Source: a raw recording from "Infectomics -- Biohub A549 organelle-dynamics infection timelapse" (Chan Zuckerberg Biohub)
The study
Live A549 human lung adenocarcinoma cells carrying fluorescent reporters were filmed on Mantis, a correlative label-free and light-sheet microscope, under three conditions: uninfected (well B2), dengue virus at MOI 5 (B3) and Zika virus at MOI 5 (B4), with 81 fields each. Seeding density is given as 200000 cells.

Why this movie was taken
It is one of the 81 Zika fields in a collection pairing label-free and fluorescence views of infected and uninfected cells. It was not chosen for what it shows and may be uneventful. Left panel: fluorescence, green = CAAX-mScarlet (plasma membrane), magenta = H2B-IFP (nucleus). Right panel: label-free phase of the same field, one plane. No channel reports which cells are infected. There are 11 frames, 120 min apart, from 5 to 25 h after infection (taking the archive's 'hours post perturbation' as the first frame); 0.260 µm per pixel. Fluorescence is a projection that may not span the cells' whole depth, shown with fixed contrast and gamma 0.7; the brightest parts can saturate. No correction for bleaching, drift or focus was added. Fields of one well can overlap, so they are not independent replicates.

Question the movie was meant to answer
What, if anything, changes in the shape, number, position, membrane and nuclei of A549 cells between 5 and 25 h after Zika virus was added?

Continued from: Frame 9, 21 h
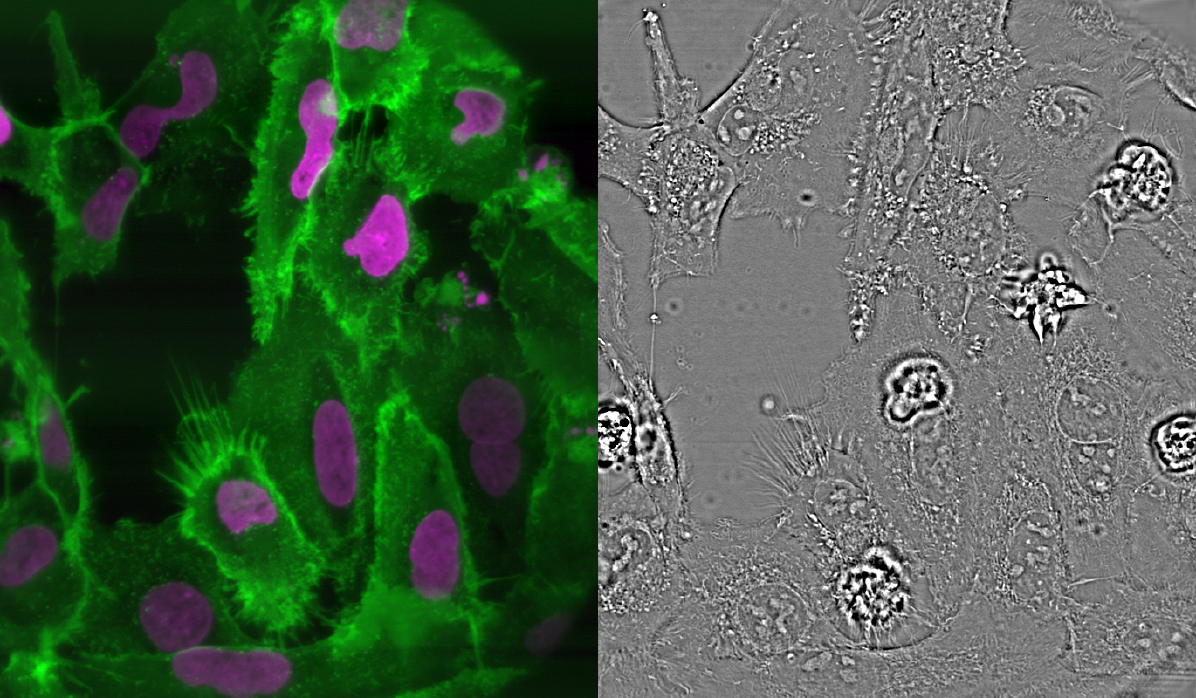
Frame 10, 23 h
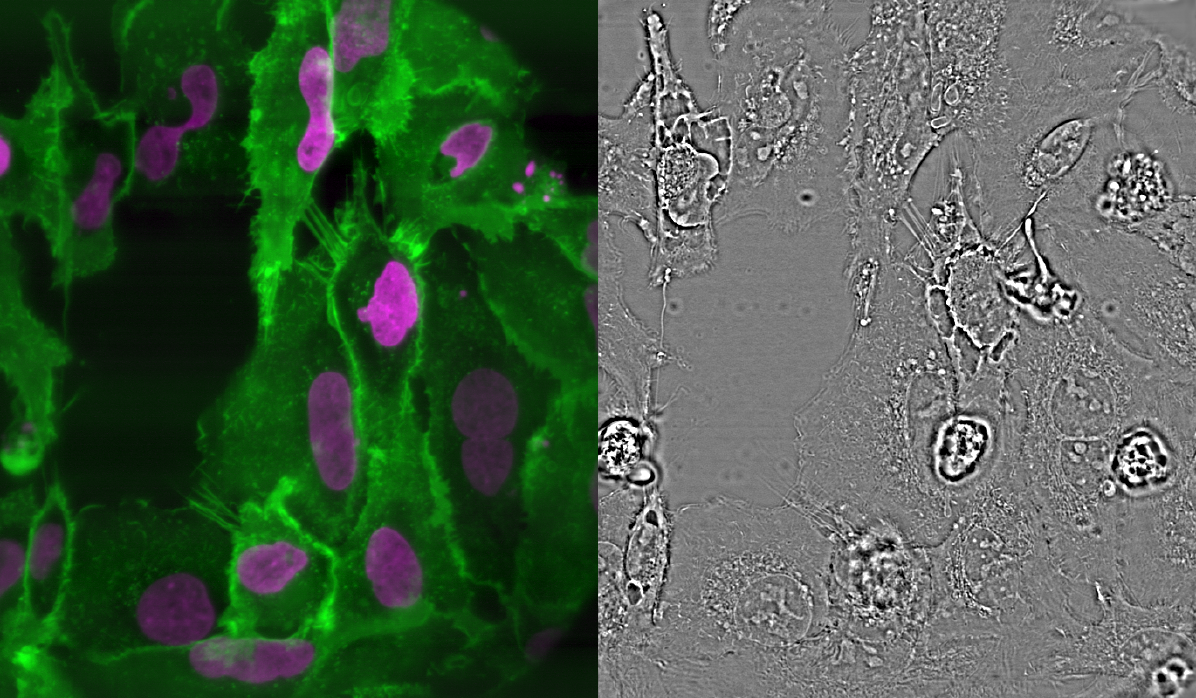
Three survivors have their thick cytoplasm drawn in around the nucleus, while no cell I can follow clearly dies in this interval. The bright-nucleus cell in the column has moved about one nuclear length, 17 µm, toward the lower sheet, and gaps crossed by retraction fibres and ruffled membrane have opened behind it. Its phase-dense, scalloped border encloses nucleus and organelles, but the CAAX-mScarlet outline lies beyond it, leaving phase-clear spaces between. The upper left cell shows the same inside a footprint that has not retracted. The slender lower cell, which has shifted well over a nuclear length away and left a fine thread, has clear pockets at its ends. Contraction over a thin, still-attached lamella could make these spaces, and so could large vacuoles; Zika can induce ER-derived vacuoles in other work (PMC6971992). All three nuclei are intact, so apoptosis is not established. An upper column cell now holds several round, phase-clear compartments about 4–6 µm across, at least one ringed by CAAX-mScarlet.

The corpse beside the column has lost most of its H2B fragments and is drawn into a tail tethered to a neighbour. The corpse over the former migrant has blurred in phase, so the migrant may be lying beneath or engulfing it. The elongated-nucleus cell still spreads into open substrate. None of this identifies Zika as the cause.

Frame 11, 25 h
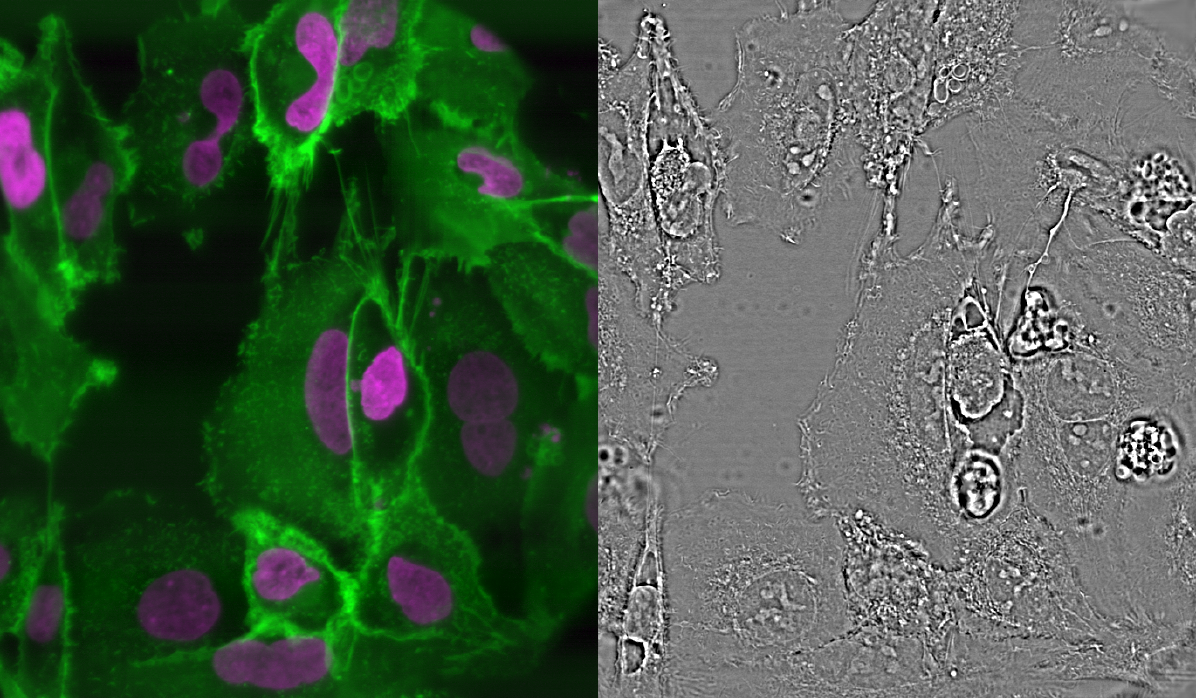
The surviving cells are still pulling, crawling and deforming one another; one corpse has disappeared, and I see no new death. The upper column cell has withdrawn its long process, leaving retraction fibres and an mScarlet-rich edge, while its intact nucleus bends. Probably actomyosin pulled the process in as adhesions released.

The bright-nucleus cell has slid about one more nuclear length toward the lower sheet and wedged beside the elongated-nucleus cell. The neighbour's nucleus is now bowed, its inner side pressed along their contact, which again favours mechanical deformation over Zika indentation. The wedged nucleus has lost about a quarter of its projected area, and phase-clear pockets still flank it. Confinement could explain this, but early apoptosis is possible; its small H2B bud has been there since at least 13 h and is no sign of death.

The upper left cell is still spread, with a ruffled margin, but keeps the phase-dense outline around its nucleus, so that state has not reversed. The cell below extends a ruffle-tipped process into open space. The corpse over the former migrant, blurred at 23 h, has given way to granular cytoplasm, which fits engulfment and digestion, though detachment is possible.

Over 20 h, motility and adhesion persisted while several cells died. Three uninfected fields show no such corpses and two other Zika fields do, so death goes with the Zika well; without infection status, no single death can be assigned to it.

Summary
A549 cells hold loose epithelial contacts but crawl readily. Actin probably extends ruffled fronts while actomyosin contraction pulls nucleus and rear forward, leaving retraction fibres. At 5 h, scattered cells bordered open space. By 9–11 h, migration had joined the upper and lower groups, and by 15 h cells had filled much of the gap. One cell had probably divided by 13 h and another by 19 h, the second pair staying linked by a thread, though neither mitosis was seen. Contacts kept remodelling: a lobed-nucleus cell tore away at 15 h, and a scalloped, contracted migrant respread by 11 h.

One cell probably underwent apoptosis by 17 h, leaving phase-bright blebs and H2B fragments where an intact nucleus had been. At least five more were dead or dying by 19 h, and another by 21 h. Neighbours crawled into some of the vacated space, and one corpse lying over a survivor faded by 25 h, possibly engulfed. From 23 to 25 h I identified no clear new death, but gaps opened, nuclei bent one another, and three survivors showed phase-clear spaces around a drawn-in perinuclear cytoplasm that had not visibly recovered.

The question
This movie answers the question partly. Cells spread and joined (5–15 h), then several died (17–21 h), while survivors later narrowed or pulled apart (23–25 h). Nuclei in the field rose from about 17 to about 24 at 15 h, mainly through migration, then fell to about 20 after the deaths, so their number does not measure growth. Membrane ruffles, fibres and contacts persisted throughout. Nuclei bent and straightened, but indented ones were present at 5 h and also occur in uninfected fields. Three uninfected fields filmed the same way show no apoptotic bleb clusters up to 25 h. Two other Zika fields do: several from about 21 h in one, a single one at 25 h in the other. Death therefore goes with the Zika well, and illumination alone is a poor explanation. This is still one well per condition, with infection unmarked, so no individual death can be assigned to the virus. Deaths here come slightly before the roughly 24 h at which infected A549 layers begin to round up in other work (PMC9431523).

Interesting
1. Deaths were scattered and fell largely within 17–21 h here, but later in the other Zika fields, so they were not synchronous across the well. Local differences in infection onset or cell density could explain this. I am confident of several deaths and moderately confident that they relate to Zika. Caspase-3 and Zika envelope staining, with blinded death counts across all fields and an unilluminated infected well, would test it.

2. Nuclei deformed reversibly, and the wedged cell at 25 h bowed its neighbour's nucleus. Contact forces are the likely cause, with moderate confidence; lamina weakening could contribute. Lamin A/C staining, traction measurements and myosin inhibition would test it, alongside NS4B or dsRNA staining for replication sites.

3. From 23 h, an upper column cell held several round, phase-clear compartments, some ringed by CAAX-mScarlet, while three others had larger clear spaces beside the nucleus. The rings could be macropinosomes or swollen endosomes; Zika can induce vacuoles in other work, though those are mainly ER-derived (PMC6971992), and an uninfected cell also held a large round compartment. I am fairly sure of the structures, not their origin. Dextran uptake, with Rab5, LAMP1 and ER markers, would distinguish these.

